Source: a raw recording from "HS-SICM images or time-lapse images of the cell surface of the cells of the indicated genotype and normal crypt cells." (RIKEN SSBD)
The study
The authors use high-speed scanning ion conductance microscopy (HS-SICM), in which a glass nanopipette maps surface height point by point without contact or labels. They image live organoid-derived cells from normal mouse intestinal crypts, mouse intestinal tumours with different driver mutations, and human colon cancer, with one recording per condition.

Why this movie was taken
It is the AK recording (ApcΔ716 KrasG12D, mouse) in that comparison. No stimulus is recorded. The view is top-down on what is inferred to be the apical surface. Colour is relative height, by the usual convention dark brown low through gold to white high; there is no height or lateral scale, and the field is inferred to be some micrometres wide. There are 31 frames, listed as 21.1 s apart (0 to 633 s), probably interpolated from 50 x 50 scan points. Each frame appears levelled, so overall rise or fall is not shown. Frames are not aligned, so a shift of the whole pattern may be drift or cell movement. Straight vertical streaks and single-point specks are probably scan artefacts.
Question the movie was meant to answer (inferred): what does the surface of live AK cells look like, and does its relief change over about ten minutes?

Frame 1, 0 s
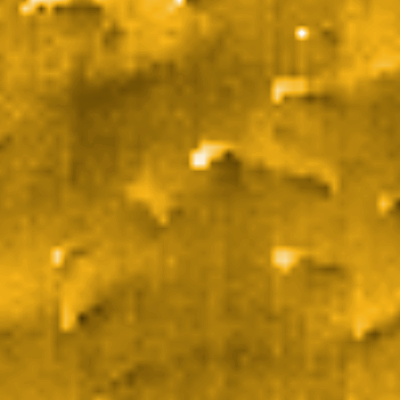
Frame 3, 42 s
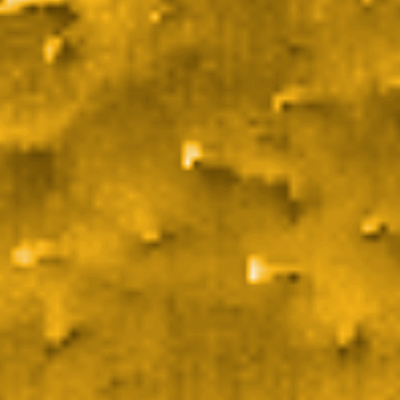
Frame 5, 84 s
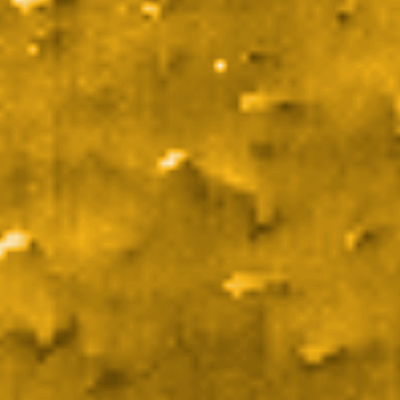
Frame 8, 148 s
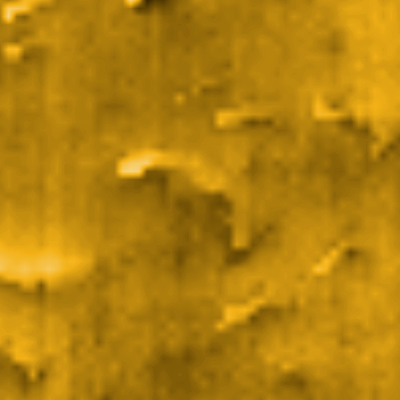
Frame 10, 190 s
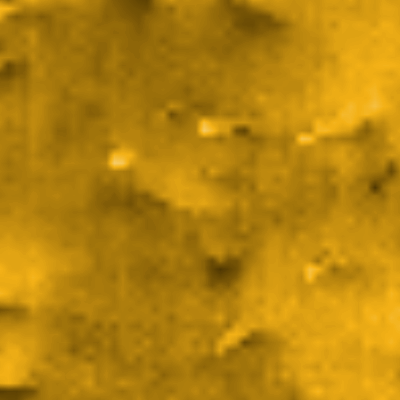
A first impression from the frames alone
Landmarks spread apart vertically early and draw together later, matching the fall and return of relief. Frames: from 0 to about 232 s the lower landmarks move down faster than the hooked protrusion, so its vertical separation from the lower-right peak grows by roughly a third. From 338 to 633 s the upper-right small peak moves steadily down while the lower-right peak site hardly does, and their vertical separation shrinks by roughly 30%. These are eye estimates. A fixed scan distortion gives a constant stretch, not one that reverses. Steep folds fall from about 6% to 1% of the field in the first part and return to about 5% in the second. Inference: some folds may be wrinkles that are pulled flat when the cortex or cell surface stretches and buckle when it converges, rather than each being pushed up by its own actin.

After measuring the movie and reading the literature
Surface bumps spread, then perhaps draw slightly together
On one live mouse intestinal tumour cell surface, bumps moved apart in one direction for about five minutes while folds faded; most bumps then drew slightly closer as folds returned, but this second half is weak and nothing shows that stretching controls the folds.

What is missing comes first: no rigid-sample scan, no imposed stretch and no label exists, and this is one recording. The cause of any motion is therefore untested.

The movie shows small peaks and ridges on a live AK tumour cell surface drifting left and down. The first reader saw them spread vertically, then draw together, as folds faded and returned, and suggested wrinkles pulled flat and then buckled.

The spreading is real in the pixels. Seven of 10 landmark pairs separate in the first 15 frames; the upper and lower-right peaks go from 170 to 233 px. A patch tracker that recovers imposed strain gives +0.10 to +0.21 over 11 intervals. It is uneven: the hook closes on the upper peak while leaving the lower ones, so it is not one clean stretch.

The drawing together is weaker than described. Eleven of 18 late pairs shrink and 2 grow, which favours the first reader, but the pairs share landmarks. The cited pair shrinks 15%, with a gap in the lower peak's identity. Landmark fitting gives -0.19 (interval -0.45 to +0.06), dense fitting +0.03 (interval -0.07 to +0.15). The spread stops; its reversal is not established.

Folds do fade and return: steep area 14%, 6%, 12%. This happens on surface carried over from earlier frames, not mainly because new surface enters, although the patch around the upper peak recovers only partly.

The link between stretch and folds is the part that fails. Smoothed strain and fold change correlate at -0.83, but with each half's mean removed the value is -0.02, or +0.16 to +0.22 with landmarks. It is 1 coincidence of two phases in 1 movie, and 0 of 3 other testable movies show it. Late shortening in the dense fit, if real, runs along x, as do the ridges, opposite to simple buckling.

A fixed nonuniform scanner error could change separations, contrary to the first reader. Velocities differ at the same place, and a changing vertical gain alone would not make some pairs close as others open, but tilt and creep remain possible.

I favour individually moving, turning-over protrusions on a drifting surface (about 60%, inferred). Loss of folds with cell extension is already described in neutrophils (PMC5575107) and in SICM of osteoblasts (PMC7961864). The source paper was not found.

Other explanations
1. Stretch flattens wrinkles and convergence buckles them (first reader), about 12%. For: direction is right early (ridges mostly along x, steep slopes 60-80 degrees from x); both phases have the right sign in landmark pairs (7 of 10 grow, 11 of 18 shrink). Against: late convergence includes zero in both fits; no link within either half; 0 of 3 other movies. Late shortening in the dense fit is along x (-0.22 over intervals 22-30, interval -0.42 to -0.01; -0.12 with interval including zero over 17-30), the wrong direction for ridges along x. A geometric stretch of frame 1 by 1.25 lowers steep area only 14.0 -> 13.2%; this does not model true unfolding.
2. Early half only (stretch helps unfold, return by another route), about 15%. For: fall occurs on carried-over surface. Against: one event, no within-half correlation.
3. Scan distortion or cell tilt/rotation producing the changing separations, about 13%. A fixed NONUNIFORM scanner error can change separations as landmarks drift, so the first reader's dismissal is incomplete. Against a fixed map: same place, different median velocity (one bin 9.0 early, 3.3 late px per frame). Against a changing vertical gain alone: it would scale all vertical gaps together, yet 3 of 10 early pairs shrink. Tilt, creep and mixed causes cannot be excluded without raw heights and a rigid sample.

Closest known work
Nearest opened: PMC5575107 (passages): neutrophil surface wrinkles are a membrane reserve, lost in spreading and phagocytosis and increased by osmotic shrinkage. Same: folds lost as surface extends. Differs: neutrophils, FRAP and SEM, experimental manipulation.
PMC7961864 (passages): SICM of osteoblasts, dynamic ruffles; excess surface area falls as adhesion area grows. Same: SICM, folds against spreading. Differs: compared among about 40 cells, 68 min per image for the live overview, no local strain.
Not opened, abstract only: PMC10238495 (self-evolving actomyosin microridges in zebrafish); PMC11026456 (membrane-cortex attachment in colorectal cancer organoids).
Left as new: only frame-by-frame landmark separation beside fold area in one AK movie, without a shown link.

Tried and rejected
First flow run gave no output, repeated at quarter resolution. Rejected: the smoothed r = -0.83 as proof (vanishes within halves); fixed position-only distortion; entering surface as the main cause of fold return; my first statement that late landmarks do not converge (11 of 18 pairs shrink). Could the data handling have produced it? Drift out of view: not the relief change. Column levelling: not the relief change. Per-frame levelling and fixed colour stretch: may alter steep area, cannot be tested without raw heights. Smoothing: does create the strong correlation. Fixed colours and eye seeding affect landmark choice; the dense fit needs no seeds and confirms the early, not the late, part. Other movies' largest 11-interval vertical sums are +0.06 (crypt), +0.08 (A), +0.12 (AKTP), +0.18 (AKF, unreliable) against +0.21 in AK, so AK is not far outside. Fast axis is only weakly supported as vertical.

